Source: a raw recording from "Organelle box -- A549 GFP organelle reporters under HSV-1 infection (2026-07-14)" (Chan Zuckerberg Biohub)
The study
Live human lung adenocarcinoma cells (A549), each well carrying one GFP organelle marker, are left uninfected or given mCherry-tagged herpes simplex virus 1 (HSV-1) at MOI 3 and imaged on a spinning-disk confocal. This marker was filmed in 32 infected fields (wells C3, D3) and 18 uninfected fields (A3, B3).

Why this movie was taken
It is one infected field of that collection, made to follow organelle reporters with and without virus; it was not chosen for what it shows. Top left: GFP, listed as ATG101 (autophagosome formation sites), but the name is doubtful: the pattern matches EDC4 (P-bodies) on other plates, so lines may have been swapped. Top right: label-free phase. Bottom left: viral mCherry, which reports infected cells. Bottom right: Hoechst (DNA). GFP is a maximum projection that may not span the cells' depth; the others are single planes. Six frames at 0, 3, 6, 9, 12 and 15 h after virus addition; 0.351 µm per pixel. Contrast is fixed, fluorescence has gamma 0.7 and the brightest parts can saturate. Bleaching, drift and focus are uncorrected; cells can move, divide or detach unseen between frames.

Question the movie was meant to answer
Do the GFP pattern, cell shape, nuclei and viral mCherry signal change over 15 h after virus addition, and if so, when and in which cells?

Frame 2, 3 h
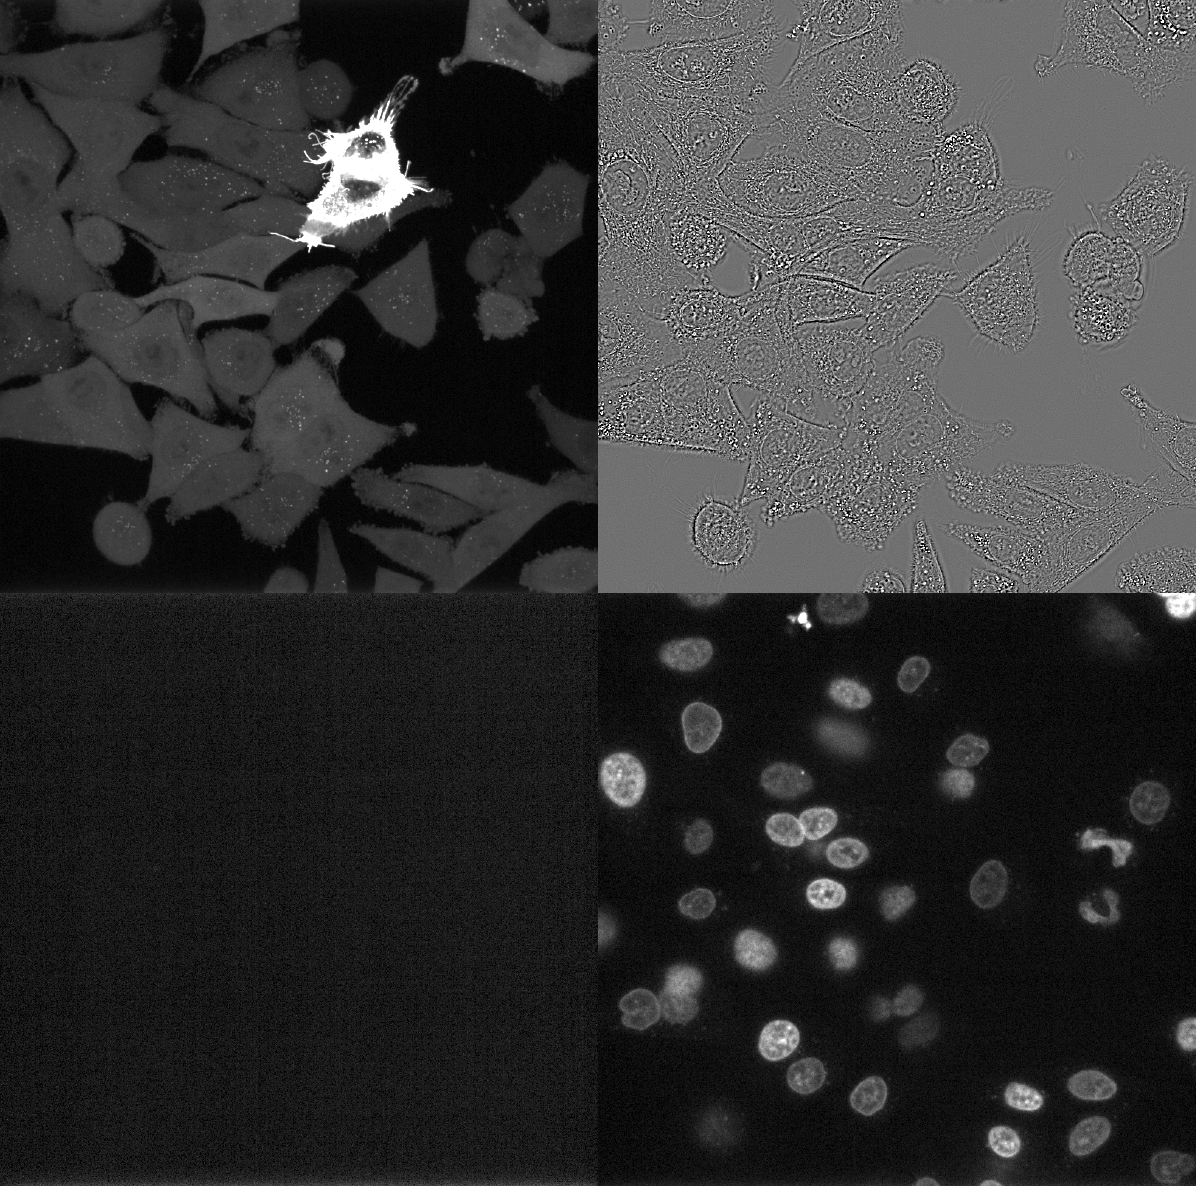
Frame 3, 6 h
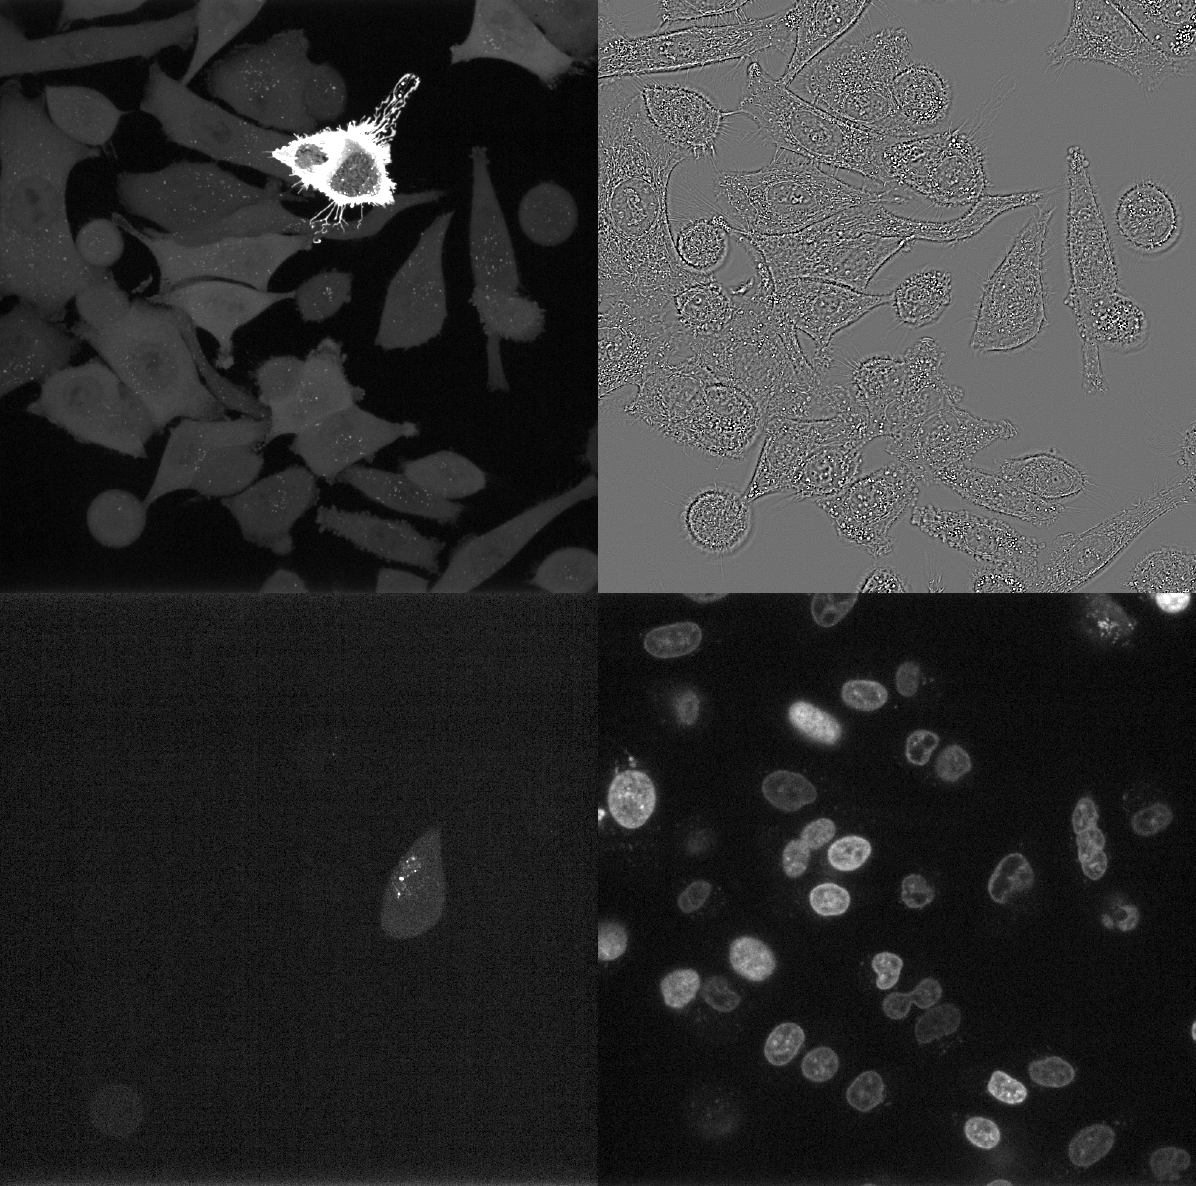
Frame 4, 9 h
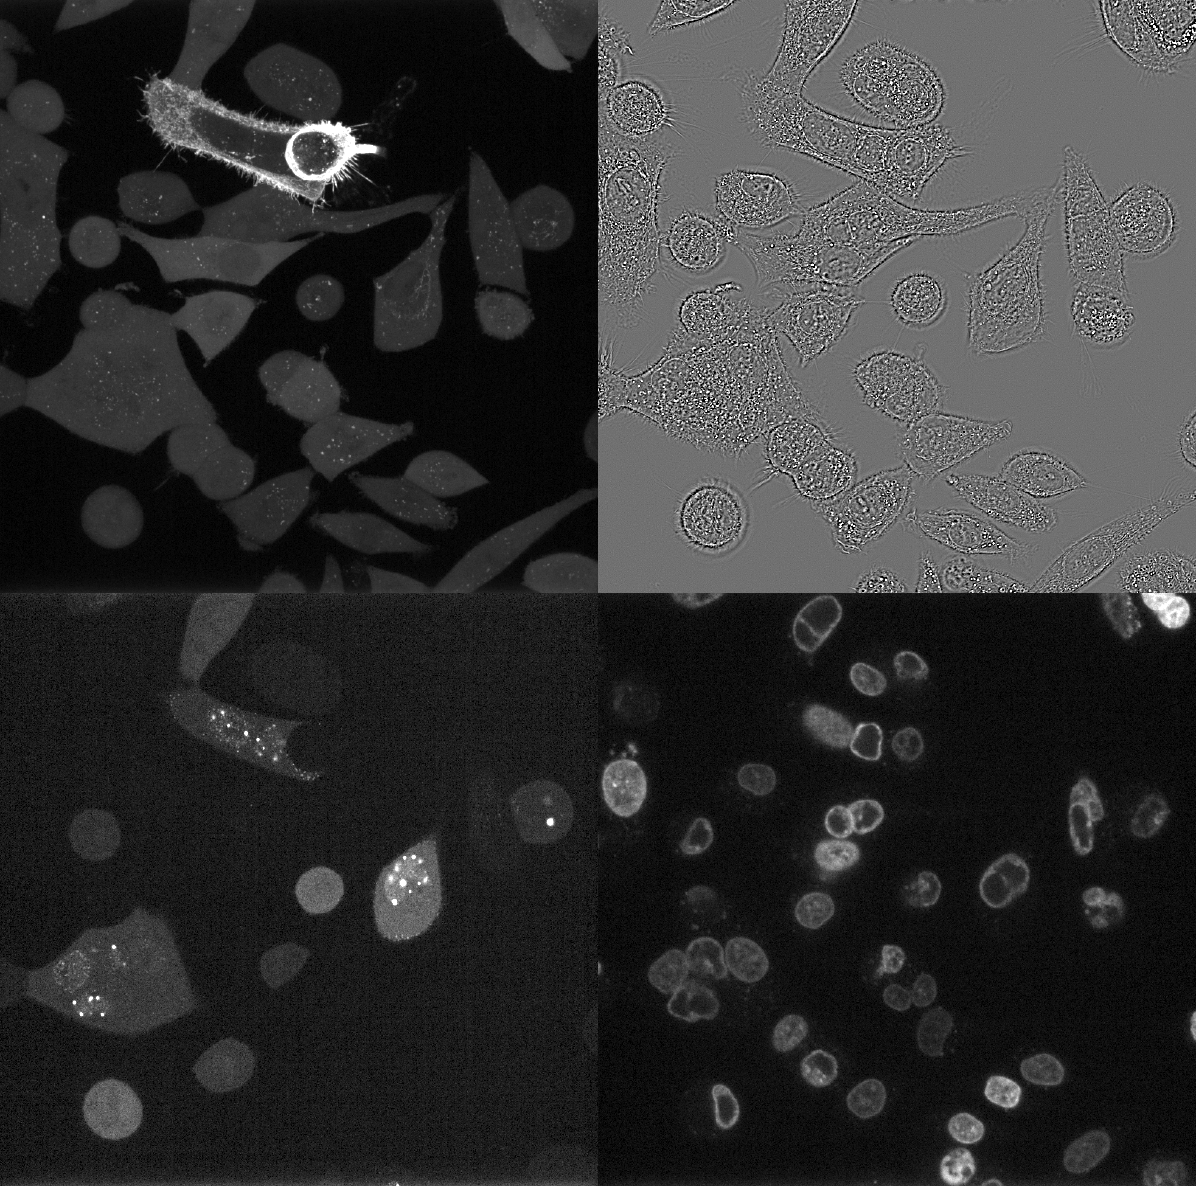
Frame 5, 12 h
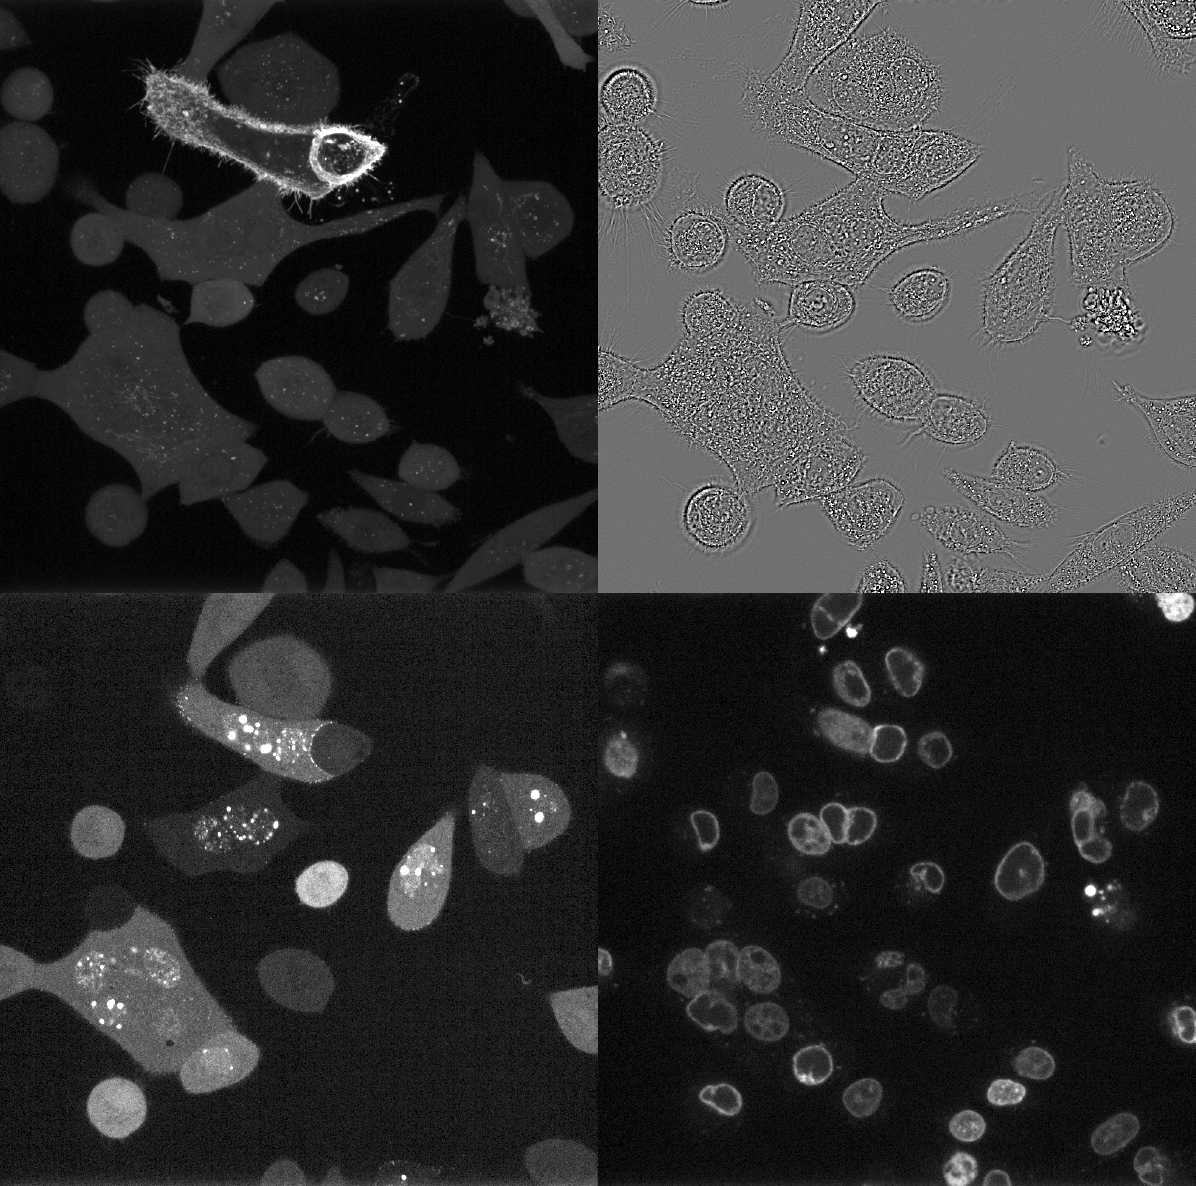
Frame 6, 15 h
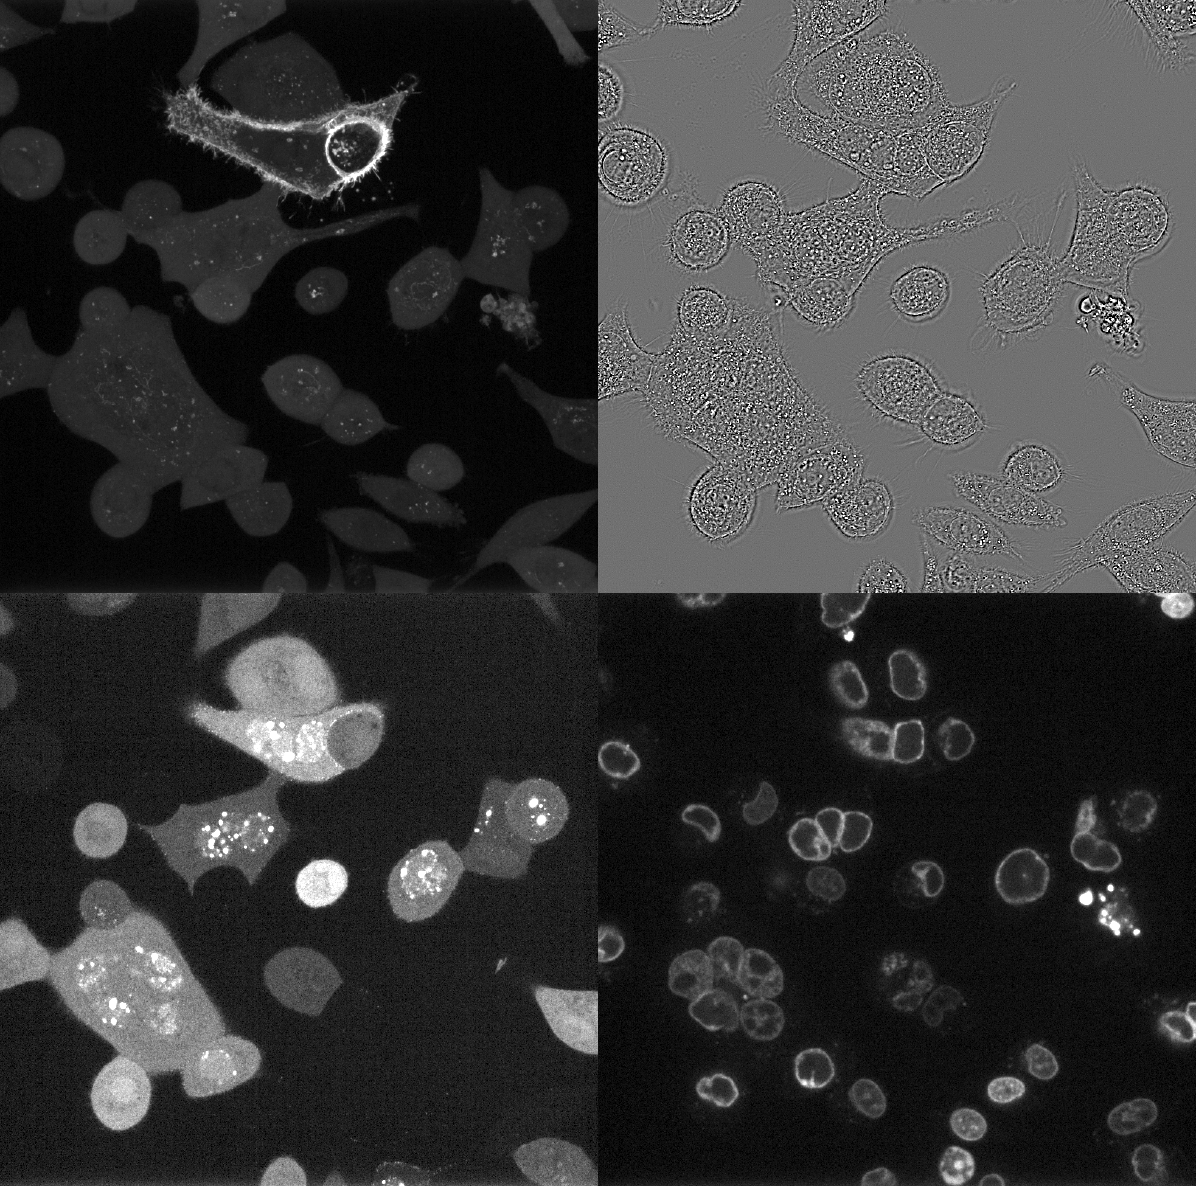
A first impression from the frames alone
MCherry dots gather on a heterotypic cell border and come to line it while the inner cell stays dim and partly enclosed. Seen: at 9 h mCherry stops sharply at this border with small dots on part of it; at 12 h dots line it; at 15 h the syncytium's mCherry and GFP wrap much of the round cell, which stays dimmer. Known: HSV-1 sorts virions and glycoproteins to cell junctions for cell-to-cell spread. Inference: virus or viral fusion protein is accumulating at a contact that does not fuse, and the enclosure may be an early cell-in-cell (entosis-like) state. Overlap in depth could mimic enclosure, and saturated GFP may add local bleed-through.

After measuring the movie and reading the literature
Virus dots line one cell-to-cell contact
In one herpes-infected fused cell, dots of the virus's red label line its contact with a neighbour it is partly wrapping and also gather at its opposite tip, but 13 other contacts counted were not lined as densely, and newly made virus is already known to gather at certain cell edges and junctions.

What cannot be tested comes first: the tagged viral protein is not named, mCherry is a single plane, and frames are 3 h apart. So virions, their release and true enclosure are inferences. The finding is one border in one syncytium.

At that border mCherry dots gather at 9 h and line it at 12 h. A strict detector finds 6 dots in 27 µm and 9 in 26 µm, against 1 and 1 on the lower edge, and 0 on the 12 h contact with the infected cell above (p=0.0006 and 0.0042 at 12 h). Shifting the hand-drawn line gave 3-10 dots at 12 h, still above those controls. Diffuse infected outlines gave 1 dot in about 480 µm, and uninfected frames none.

Projection and excerpting: only GFP is projected. mCherry is one plane, so projection cannot create the dots, but depth overlap can mimic the wrap, and display gamma was undone before measuring. Bleed-through is excluded: bright GFP away from the syncytium has no dots at 9 or 12 h. Overlap cannot make the 9 h dots, because the inner cell is then at background. Vesicles crowded in thin cytoplasm remain possible.

Several measurements go against the first reading. The opposite tip is as dotted as the border at 12 h (p=0.78). By 15 h the border has only 2 dots in 35 µm. The inner cell does not stay dim: 46.5, 137.6, then 364, with ring-like DNA. The partners may share an origin, since the bright patch held two nuclei at 3-6 h. Wrap reaches 0.63 of the circumference, in one plane.

It barely repeats. Of 13 other contacts counted in four infected fields, none reached the same density and 9 had no dots; the nearest, in field_C_3_0, had 4 in 22 µm, mostly at its horns. Contacts do not generally become lined in these data.

The best account is accumulation of viral material at a few preferred peripheral sites. HSV-1 is known to do this: capsid-tagged virus collects at the periphery and at contacts of Vero cells and can infect the neighbour (PMC10883806), and junctional delivery is reviewed in PMC8704881. What is left as new is a single A549 example with one lined and one unlined contact. Whether the dots infected the inner cell, or whether it is truly engulfed, is untested. A z-stack at short intervals with a named capsid tag would decide.

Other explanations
1. Vesicles or other mCherry-bearing bodies crowded in thin cytoplasm beside the border, not at the membrane: not excluded, about 18%. Some 9 h dots fill the lower horn, and the tip is also thin.
2. Overlap of two cells adding brightness: cannot make the 9 h dots, when the inner cell is at background; may add to the smooth rim at 12-15 h. About 5%.
3. GFP bleed-through: bright GFP away from the syncytium has no dots and little or no excess. <2%.
4. Step-edge or detector artefact: 1 dot in about 480 µm of null edges. <3%.
5. Input virus stuck on membranes: 0 dots at 0 and 3 h at the strict threshold, though single input particles may be too dim to detect. <5%.
6. True cell-in-cell (a separate question): about 10-15%. The wrap grows to 0.63, but the inner cell keeps an exposed side, and a rounded cell overlapped by a spreading syncytium would look the same.

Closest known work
PMC10883806 (opened) is nearest: HSV-1 with mRFP-VP26 and gM-pHluorin. Same: red puncta gather over hours at the periphery, at protrusions and along cell-cell contacts, at preferential sites; some clusters pass to neighbours that then become infected. Differs: mainly Vero and other lines, 1-min intervals, known capsid tag. Left as new here: only a single A549 syncytium with one lined and one unlined contact and a partly wrapped neighbour.
PMC8704881 (passages opened): review of HSV-1 virion delivery to junctions, with gE/gI. Same principle, no live A549 case.
PMC5624876 (passages opened): entosis in adherent A431 and MCF7, outer cell enclosing the invader with a flat protrusion. Similar look at 15 h; no virus.
PMC3432071 (not opened; abstract): mis-tagged VP26 aggregates in the nucleus; a caution if the tag is VP26.

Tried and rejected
- 'Different cell types': both partners seem to come from the bright-GFP pair at 3-6 h, one probably fusing with a dim neighbour (inference across 3 h gaps).
- Edge-aligned radial profiles favour bright edges by construction; not used for the claim.
- Automatic segmentation at 12 and 15 h merged the syncytium with the upper neighbour, so 'upper neighbour' values in a check describe the neighbour's outline.
- Line profiles in other movies: one apparent rim, the right pair, runs through nuclear foci; recounted, that contact has 0 dots in 29 µm.
- Loose threshold z>=4: border 15 vs lower edge 11 at 12 h and 11 vs 12 at 15 h (p=0.68). It admits noise (260-564 hits per uninfected frame) and fires on step edges, so it was replaced, but it weakens the contrast with the lower edge.
- Rim-to-cytoplasm ratio: median 1.41 at the border at 12 h vs 1.04 at the lower edge, but 1.01 vs 1.01 at 15 h, and at 9 h 1.40 vs 1.44 at the left tip.
- Searches for HSV-1 cell-in-cell states or syncytia enclosing neighbours returned no match; a limited index does not show absence.

